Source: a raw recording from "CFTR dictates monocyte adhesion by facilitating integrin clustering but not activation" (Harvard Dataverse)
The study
The authors ask how CFTR, the chloride channel mutated in cystic fibrosis, affects monocyte adhesion and the integrins that mediate it. Flow-chamber recordings were made on three days, with or without the chemokine CCL2 and with 0, 10 or 50 µM CFTR inhibitor.

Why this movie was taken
It is one field of many, from 8 September 2022, without inhibitor and (inferred from the folder label) without CCL2. Monocyte source is not recorded for this assay; other folders use human blood monocytes. The run is labelled '5P10I'; the paper describes a coating of P-selectin and ICAM-1. 'Adherence' names the assay, not each cell's behaviour. Greyscale is transmitted light with DIC-like relief; nothing is labelled, so integrins cannot be seen. Dark bands at top and bottom appear to be channel walls. Flow direction is not recorded for this file (right to left in most others); shear stress and time since perfusion began are unknown. 200 frames, every third raw frame, 0.3 s apart, 0 to 59.7 s (rate inferred); 512 x 512 px, about 0.97 µm per pixel (inferred). Contrast is fixed; there is no registration or shading correction. Cell density differs between fields.

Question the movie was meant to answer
How do monocytes interact with the coated surface under flow without CCL2 or CFTR inhibitor?

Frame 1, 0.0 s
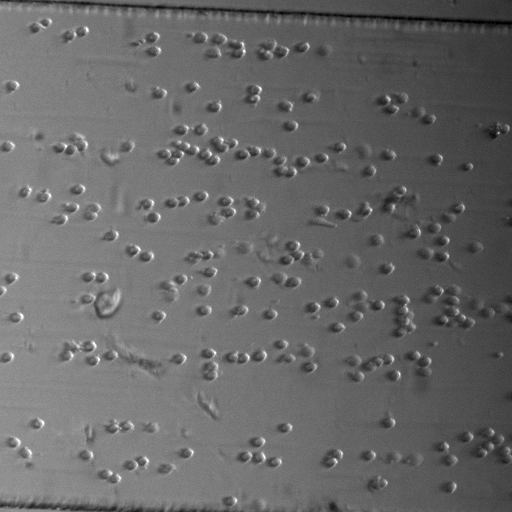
Monocytes in this chamber meet a stand-in for inflamed vessel wall: P-selectin and ICAM-1, if the coating matches the paper. In known leukocyte recruitment, PSGL-1 on the cell forms short-lived, force-bearing bonds with P-selectin, so the cell tethers and rolls. β2 integrins such as LFA-1 then bind ICAM-1, and when activated they hold the cell firmly. CCL2, through its receptor CCR2, normally speeds that activation. Here CCL2 is apparently absent and CFTR is not inhibited, so this field asks how far selectin bonds and baseline integrin activity take the cells, a reference for the treated runs.

The surface is already well populated, with nearly 200 cells, so capture began before recording. Most are compact and round, with steep relief. Nearly a fifth look broader and softer. They are not streaked, as cells carried in the flow would be, so they have probably begun to flatten on the coating, which lowers a cell's relief; a cell lying out of focus would look similar. Many cells sit in pairs, short chains or small clumps. Captured cells may be catching others from the stream, as leukocytes do elsewhere through L-selectin and PSGL-1, but cells that clumped beforehand would look similar. One frame cannot separate rolling from arrest; displacement over the coming seconds will.

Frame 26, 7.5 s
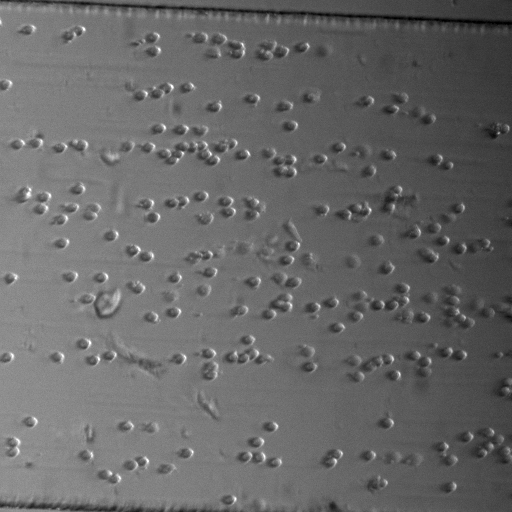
The monocytes now split into two states. A minority creep downstream, all right to left like most files here, while many neighbours hold position. Singles near the middle and far right advanced roughly 15-20 µm in 7.5 s, about 2-2.5 µm/s. That slow pace fits rolling, in which P-selectin-PSGL-1 bonds probably form at the front and break at the rear, though spin itself is not resolved.

The difference is local. Above the large angular particle, one cell of a touching pair left its stationary partner. Just to the particle's upstream side, another covered about 30 µm by 5.1 s, then held still, too briefly to call firm adhesion. Stationary cells may have baseline β2 integrin bonds to ICAM-1, but denser selectin bonds or nonspecific sticking could also hold them.

A cell also appeared after 6.3 s in the open gap downstream of a stationary monocyte, so the surface is still being populated. It may have touched that monocyte first, but the contact was not seen.

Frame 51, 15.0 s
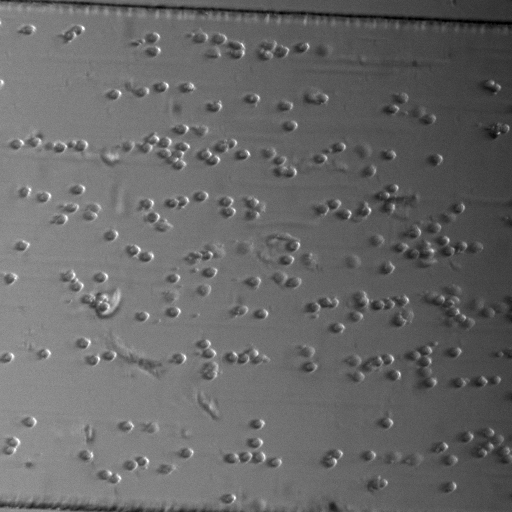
Adhesion in this field is proving reversible and uneven, as expected if many bonds are short-lived. A small mid-channel cluster crept, slipped about 10-15 µm around 12 s and was held among resident monocytes until 13.5 s. It then tore free and by 14.4 s had lodged against the angular particle, roughly 140 µm downstream, leaving the residents behind. Its cell-cell contacts outlasted its bonds to the surface and to those residents; the particle probably stops it mechanically, which is not integrin arrest.

A single cell just upstream of the particle also slipped about 50 µm by 8.7 s and stopped beside a stationary monocyte, supporting the earlier caution about brief holds. The far-downstream single moved in steps, up to about 10 µm/s, then nearly stopped after 12.6 s, fitting bond rupture and rebinding.

A large aggregate crossed near the upper wall at roughly 250 µm/s between 11.1 and 11.4 s and was gone by 11.7 s without sticking. A monocyte in its lane shifted about 15-20 µm around then, perhaps knocked loose. Meanwhile most neighbours held position, and new cells entered along the upstream edge.

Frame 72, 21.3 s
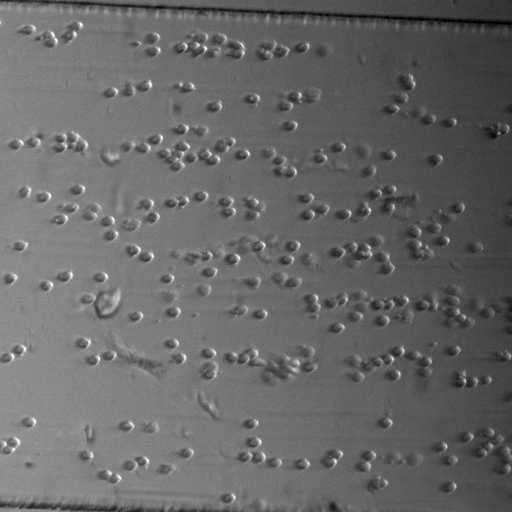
Adhesion here now looks like a spectrum of bond strengths. A large aggregate entered after 18.0 s and moved in lurches: it slowed to roughly 25 µm/s beside a row of monocytes at about 20.1-20.4 s, jumped some 40 µm in the next 0.3 s, slowed again and was still blurred by motion at 21.3 s. Brief contacts with the cells or surface may have braked it. Two neighbours shifted about 15 µm as it passed, yet several others close to its path held, which argues against merely loose resting. That resistance fits dense selectin bonds or baseline β2 integrin-ICAM-1 bonds, but nonspecific attachment remains possible.

One holder toward the upper wall has flattened. It was a round body with a faint veil at the start and is now a broad, low disc, after another cell rode over it and moved on to the next monocyte. Spreading of this kind points to an active cell response, and probably to a firmer hold.

Weaker holds kept failing. Most of the cells lodged on the angular particle left between 18.0 and 19.2 s, supporting mechanical trapping over integrin arrest. A mid-channel cluster farther upstream slipped at about 30 µm/s, then nearly stopped after 17.1 s, as if bonds re-formed. Far upstream, a small clump slid and came to lie against stationary cells.

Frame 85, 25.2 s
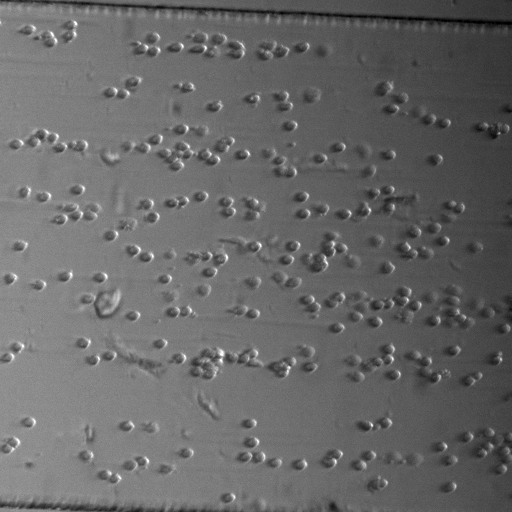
The large aggregate is now splitting, as its surface bonds and cell-cell contacts fail at different places. It braked against a group of resident monocytes and by 21.6 s was sharp, creeping at only about 5 µm/s. It stretched along the flow, then parted by 24.0 s. A tight knot of cells stayed behind on a patch that had been bare before it arrived, so these were shed from the aggregate rather than residents it had covered. The larger part slipped about 45 µm and packed around the next group of residents by 25.2 s. Drag probably pulled the exposed cells harder than their mutual contacts could bear, while the shed knot's bonds to the coating held.

Monocytes also seem to help one another land. Nearer the lower wall, a fast cell overlapped a stationary monocyte at 24.6 s and lay about 20 µm downstream by 24.9 s. That fits secondary capture, although overlap does not prove contact. The mid-channel cluster slid about 40 µm by 23.4 s, then held nearly still. Many singles barely moved, so the stable fraction persists.

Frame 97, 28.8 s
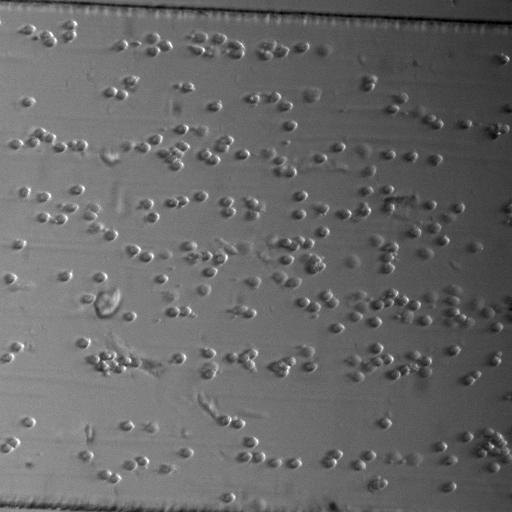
The large aggregate keeps being stopped by whatever stands in its way, and is torn off again within a second or two. It stayed packed around the residents until about 26.1 s, then broke away and exposed them still in place. From 26.4 to 27.3 s it caught on the fuzzy strand beside a resident, where snagging may have held it. By 27.9 s, about 95 µm beyond its last stop, it was packed around two resident monocytes and held there to 28.8 s. The residents probably act as anchors, through cell-cell bonds or simple obstruction; a stop this brief is not proof of integrin arrest.

Nearer the lower wall, one of a pair left after 27.3 s, and by 27.9 s a newcomer lay beside a single monocyte farther downstream. The pair settled with the resident apparently displaced about 10 µm. This again fits secondary capture, with the collision perhaps breaking older bonds.

In mid-channel, a slowly creeping monocyte released after 26.4 s, jumped about 30 µm, then slowed to roughly 15 µm/s, as if bonds partly re-formed. Cells from the cluster upstream slid up against another resident, not into the place it had left. Many singles still hold, so release remains local.

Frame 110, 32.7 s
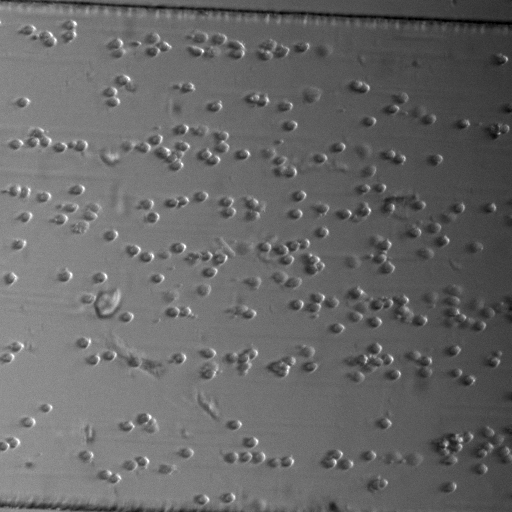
The resident monocytes are proving better anchored than the aggregate that had packed around them. It broke loose at 29.7 s, about 2 s after stopping, while both residents kept their places. By 30.0 s it was pressed against two more residents at the downstream edge, was held there about a second, and then left them too. It also left one cell behind on the fuzzy strand. Residents' bonds to the surface therefore outlasted their contacts with the aggregate, supporting transient holding or obstruction rather than integrin arrest of the clump.

A second large clump, near the upstream edge toward the lower wall, is now breaking up more slowly. It crept at about 10 µm/s, spread along the flow, and by 32.7 s its compact front lay among resident monocytes with several cells strung out behind. Uneven surface bonds probably hold the trailing cells while drag pulls on the rest.

Release and landing continue together. One of a pair nearer the lower wall left between 30.0 and 30.6 s, and by 30.9 s a cell lay over a flattened resident about 80 µm downstream. It may be the same cell, but its transit was not resolved. Many singles still hold.

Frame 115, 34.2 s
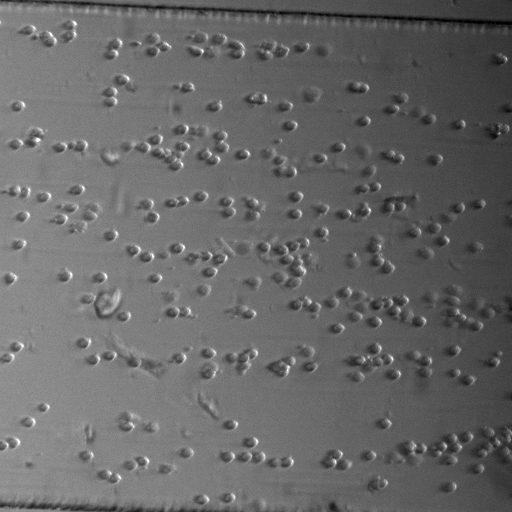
The second large clump is coming apart by spreading cell by cell along the coated surface. Its cells opened into a looser group by 33.3 s as the front crept at nearly 20 µm/s. A few leading cells then jumped about 15 µm by 33.6 s and slowed to under 10 µm/s, leaving most of the group behind. Drag probably broke the weaker cell-cell contacts, while fresh surface bonds, perhaps to P-selectin, braked the leaders. More cells entered behind along the same lane, so this part of the surface is filling from arriving clumps as well as singles.

Short slips elsewhere repeatedly ended against neighbours. The mid-channel cluster moved about 15 µm and now abuts a resident group. Far downstream near the lower wall, the middle monocyte of a trio left the flattened cell it had overlapped after 33.9 s and by 34.2 s had slid about 12 µm onto the next, still blurred by motion. Contact may stabilise these cells or merely obstruct them. Many singles remain in place, so partial release coexists with a durable fraction.

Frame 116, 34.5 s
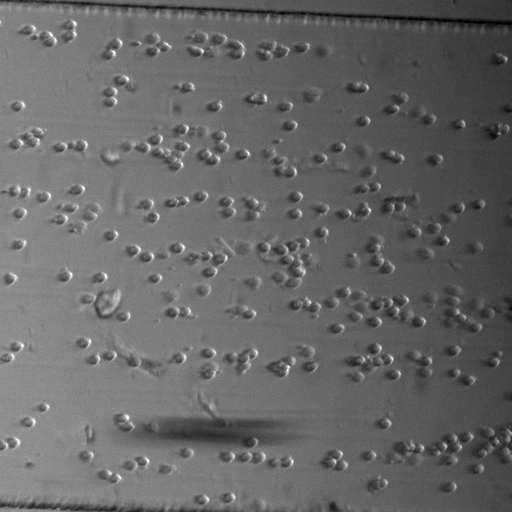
A fast-moving body, probably a large aggregate, is crossing above the coated surface toward the lower wall, while most resident monocytes hold. It leaves a blurred streak about 200 µm long; at such speed it has little chance to form bonds, unlike the earlier clumps that crept along the coating, though its identity is unresolved.

One single monocyte under the streak shifted about 8 µm downstream and now abuts a fibre-like strand. Just beyond the streak's lower edge, another did not move. In the pair ahead, the upper cell slid about 7 µm more and is now sharp beside its stationary partner. It was already in motion before the body arrived, so its slip fits spontaneous bond rupture and recapture by the neighbour. For the first single, contact or a brief rise in local shear could explain the shift, but spontaneous rupture could too.

The second clump's leading cells crept about 5 µm more. Most other monocytes held, so the disturbance stayed local.

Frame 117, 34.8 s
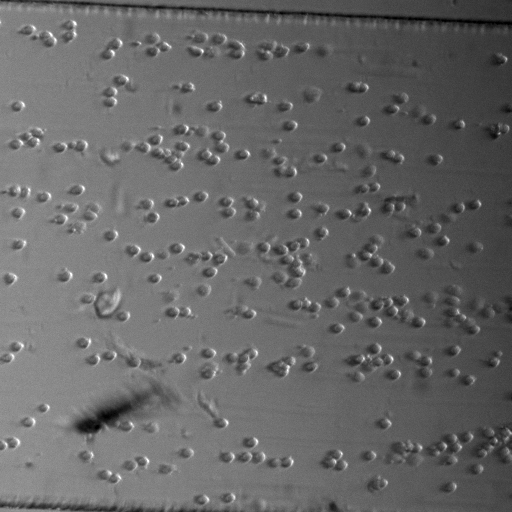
The fast body has slowed and turned oblique across the flow. Its leading end is now fairly distinct beside a small piece of debris, while its trailing end is blurred, as if the front has caught and drag is swinging the rear around it. It is roughly 100 µm long, but motion blur hides its width and make-up. A snag like this needs no adhesion molecules and says nothing about integrins.

The monocytes beneath its path mostly stayed put. The one against the fibre-like strand, a flattened cell and the lower cell of the pair all held, so the single that had shifted slipped only briefly and was caught again. The pair's upper cell is hidden by the body or has been displaced.

Far from it, a single far upstream slid about 5 µm toward a neighbour, and a cell emerged from a small mid-channel cluster to lie about 10 µm downstream. Slips like these continue without the passing body.

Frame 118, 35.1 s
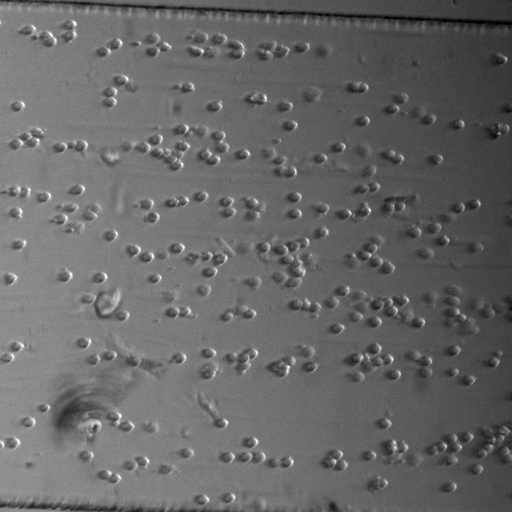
The snagged body is now pivoting on its caught end while flow sweeps its free end downstream. By 35.1 s its blur forms concentric arcs around the debris, over an end that has barely moved since 34.8 s. Any elongated body tethered at one end would swing like this under drag, so a mechanical catch remains the best reading, with no monocyte adhesion needed.

The monocytes around it mostly hold. The pair's upper cell is visible again, about 8 µm farther downstream than at 34.5 s but still beside its unmoved partner. The body may have pushed it, or it may have gone on slipping as it had before. The singles just downstream stay in place, so their bonds withstand whatever local disturbance the swing creates.

In mid-channel, a fast cell that was a streak just upstream of a small group is gone, and a sharp cell now lies immediately beyond that group. This fits another secondary capture, though the contact was not resolved. Near the upper wall one monocyte slipped about 5 µm from its neighbour, and the second clump's leaders shifted again.

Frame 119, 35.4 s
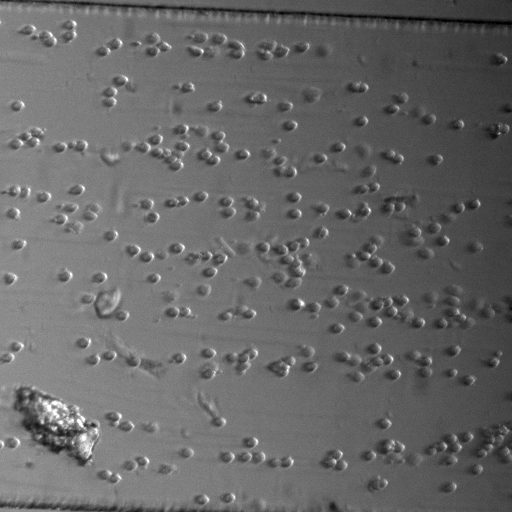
The swinging body has come almost to rest downstream, and it is now clearly a bulky, granular mass. By 35.4 s it is sharp, about 100 µm long and 45 µm wide, lying obliquely with one end near the former pivot. The smooth, faceted piece at that end is wider than the debris that caught it, so it probably belongs to the mass. Packed cells, a clot-like clump or non-cellular debris could all look like this. The stop is best read as a mechanical catch, not arrest by β2 integrins.

Three resident monocytes in its path are no longer visible and may be covered or swept away; only the mass moving off would tell. The pair just upstream and a single just downstream still hold, so the disturbance remains local.

Elsewhere, a monocyte slid about 12 µm downstream from a group upstream of mid-channel, and another cell appeared beside a crowded group farther upstream. Small releases continue independently of the mass.

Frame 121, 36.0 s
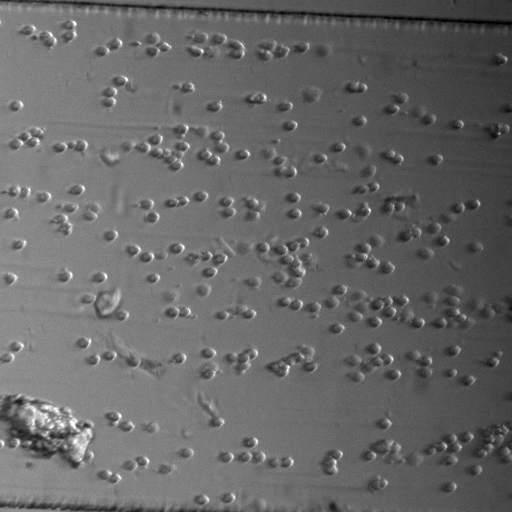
The large mass is turning into line with the flow while its former pivot end lags. Its downstream end advanced nearly 20 µm by 36.0 s, but the end near the debris moved only about 6 µm, as if the mechanical catch slips under drag. One round cell is now exposed behind it, so at least one of the missing residents may have been covered rather than swept away. The single just downstream still holds beside the mass.

Secondary capture is better resolved upstream of mid-channel. A monocyte overlapping a stationary one at 35.4 s was partly clear by 35.7 s and lay about 11 µm downstream at 36.0 s, while the resident stayed put. The resident probably slowed it long enough for new P-selectin bonds to form.

Nearer the lower wall, a monocyte left its neighbour after 35.7 s as another appeared in a group about 40 µm downstream. They may be the same cell, but its transit was not seen. Most others held.

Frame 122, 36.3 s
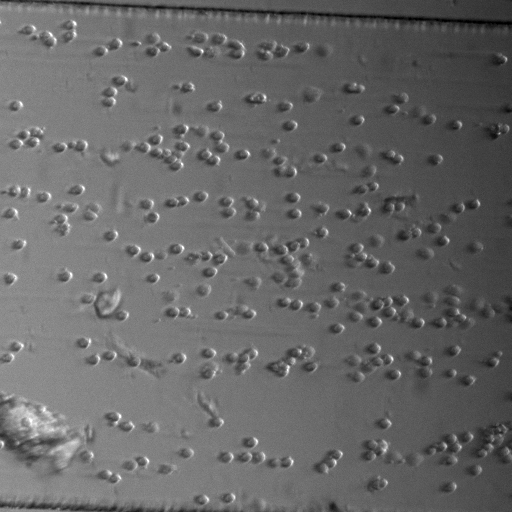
The large mass has slipped off its snag and is moving downstream again, while a monocyte it had been covering stays put. By 36.3 s the mass is blurred, its trailing end has shifted roughly 10 µm and the small debris piece stands clear behind it. Drag probably overcame a purely mechanical catch. The round cell partly exposed at 36.0 s is now fully visible in the same place, so at least this monocyte's surface bonds withstood the mass passing over it. The single beside the mass's lower edge is no longer visible, either covered or dislodged.

Elsewhere, short slips continue in cells far from the mass. The lowest cell of a trio nearer the lower wall slid about 7 µm while its two neighbours held, and one monocyte upstream of mid-channel moved about as far. Such small steps fit bonds breaking and quickly re-forming. Slightly upstream of the trio, the second clump's leaders slid off the flattened residents they had overlapped and are now sharp as separate cells against a round one. Their earlier softness was mostly motion blur, so this is a stop, not a settling from above.

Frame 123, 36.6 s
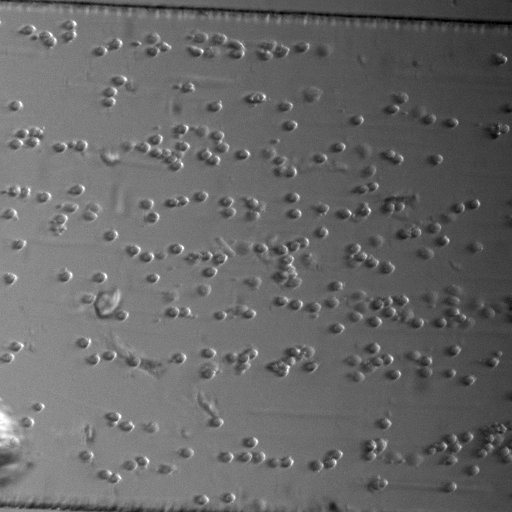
The mass has been swept off the coating, and the monocytes it ran over are still in place. Once free of its snag it moved about 60 µm in 0.3 s, roughly 200 µm/s, and only its trailing end remains at the downstream edge. Two round cells now stand clear where it lay. They match rounded outlines faintly visible in the mass at 36.3 s, so they are probably covered residents rather than cells just shed, and may be two of the three missing since 35.4 s. Their bonds outlasted the mass's passage, though selectin, β2 integrin and nonspecific attachment still cannot be separated. The monocyte exposed earlier also holds.

Elsewhere, the lowest cell of the trio slid another 6 µm and is parting from its neighbours, and a single far upstream moved about as far. A small two-cell clump toward the upper wall has vanished; a faint streak about 140 µm downstream may be that clump carried away, suggesting its bonds failed without re-forming.

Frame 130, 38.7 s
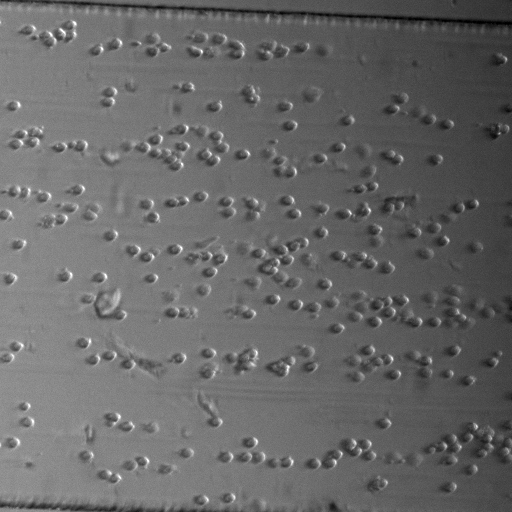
The monocytes the mass had covered are still held, so their attachment survived its whole passage. The mass is gone by 36.9 s, and the single lost from view beside its lower edge is back in the same place near the downstream edge, so it had been covered and not dislodged. One of the two exposed at 36.6 s slipped about 8 µm between 37.2 and 37.8 s, then crept on at about 3 µm/s, so its hold is weaker or was damaged; spontaneous bond rupture would look the same.

Elsewhere, adhesion keeps turning over. Near the upper wall, the top cell of a stationary trio vanished by 36.9 s while its partners held. A fast streak, perhaps the small clump that had just torn loose upstream, crossed its lane in that same interval, so a collision probably broke its bonds.

Clumps are also redistributing among residents. One near the lower wall slid roughly 20 µm and spread beside a resident group. A small mid-channel clump disappeared as a group about 45 µm downstream became crowded by 38.7 s, probably a transfer although transit was unresolved. Several singles moved only 5-15 µm in 2.1 s, fitting slow rolling or intermittent slipping on P-selectin, while many others held.

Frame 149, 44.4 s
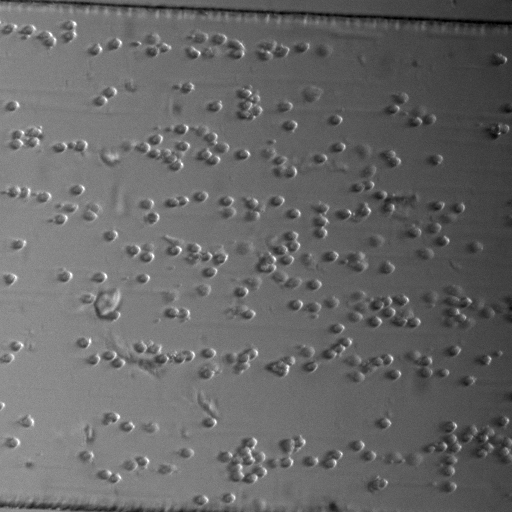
Clumps are moving through the adherent monocytes and being slowed or caught by them. Nearer the upper wall, a newly arrived clump advanced in steps from 39.6 s, averaging roughly 15 µm/s. It crossed a resident monocyte, which stayed put, and joined a smaller group by 43.5 s. Near the lower wall, a larger clump slid through the residents at roughly 20-40 µm/s, reaching a stationary row by 44.4 s. Two cells trailed behind it, either shed from the clump or knocked loose; part of the resident group it crossed was displaced while others held. Surface bonds and cell-cell contacts therefore fail unevenly, and these latest stops are too brief to call firm arrest.

Over the fuzzy strand near the angular particle, several cells joined residents by 42.6 s, some perhaps from the shrinking cluster upstream.

Some holders are changing shape meanwhile. One mid-channel monocyte that has not moved since the start has lost over 40% of its relief and looks broader, while nearby round cells stay sharp, so it is probably flattening on the coating. A creeping single, moving at about 2-3 µm/s until 43.5 s, then jumped about 17 µm and stopped beside it, fitting slow rolling on P-selectin interrupted by bond loss. Many other singles barely moved.

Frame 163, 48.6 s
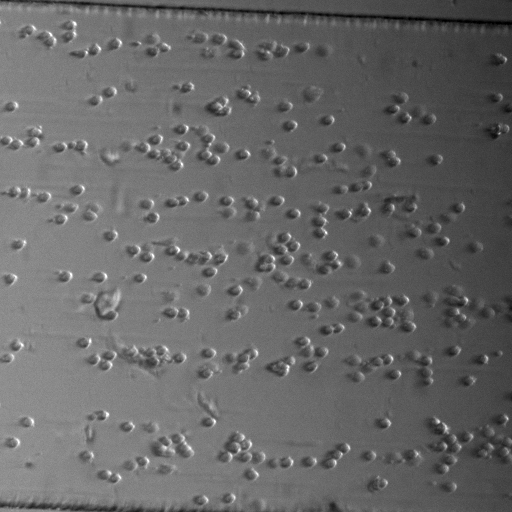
Clumps here are coming apart where drag, surface bonds and cell-cell contacts compete, and the pieces are caught again within seconds. Near the lower wall, the clump that had stopped at the stationary row crept, then stretched along the flow by 45.9 s as a smaller clump ran into it from behind. Its leading part tore free by 46.5 s, slowed by 47.1 s and repacked about 70 µm downstream, creeping at only several µm/s. Several row cells stayed behind, and the smaller clump settled against them. The pushing collision may have triggered the break, but drag alone could suffice.

Nearer the upper wall, part of the clump that had joined a small group left after 45.9 s, jumped about 28 µm to the next single and held there, while a few cells remained. That confirms its earlier stop was not firm arrest.

In mid-channel, a slanting chain loosened cell by cell, with short slips between holds. Many singles still did not move, so the durable fraction persists.

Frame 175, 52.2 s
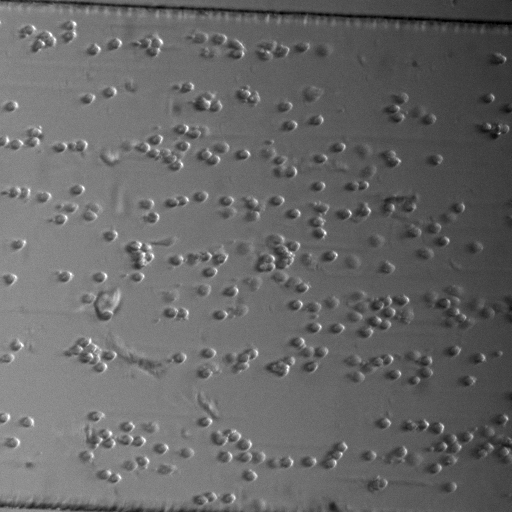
Clumps here are both dispersing onto the coating and re-forming around stationary monocytes. Near the lower wall, the clump that had repacked stretched from 49.2 s, its leading part pulled away, and by 52.2 s its cells lay loosely spread along the flow over roughly 90 µm. Its front stopped beside a small piece of debris, so trapping may contribute as well as new P-selectin bonds.

The cells gathered over the fuzzy strand near the angular particle left together between 49.8 and 50.4 s. They slid roughly 35 µm, packed against a few residents and stayed there to 52.2 s. The strand is now bare, so it had held them only temporarily, perhaps by snagging.

In mid-channel, cells slipped from the chain and gathered beside two residents by 52.2 s. This fits capture by neighbours, though obstruction could look the same. A few singles moved 10-20 µm, while many did not move, so the durable fraction persists.

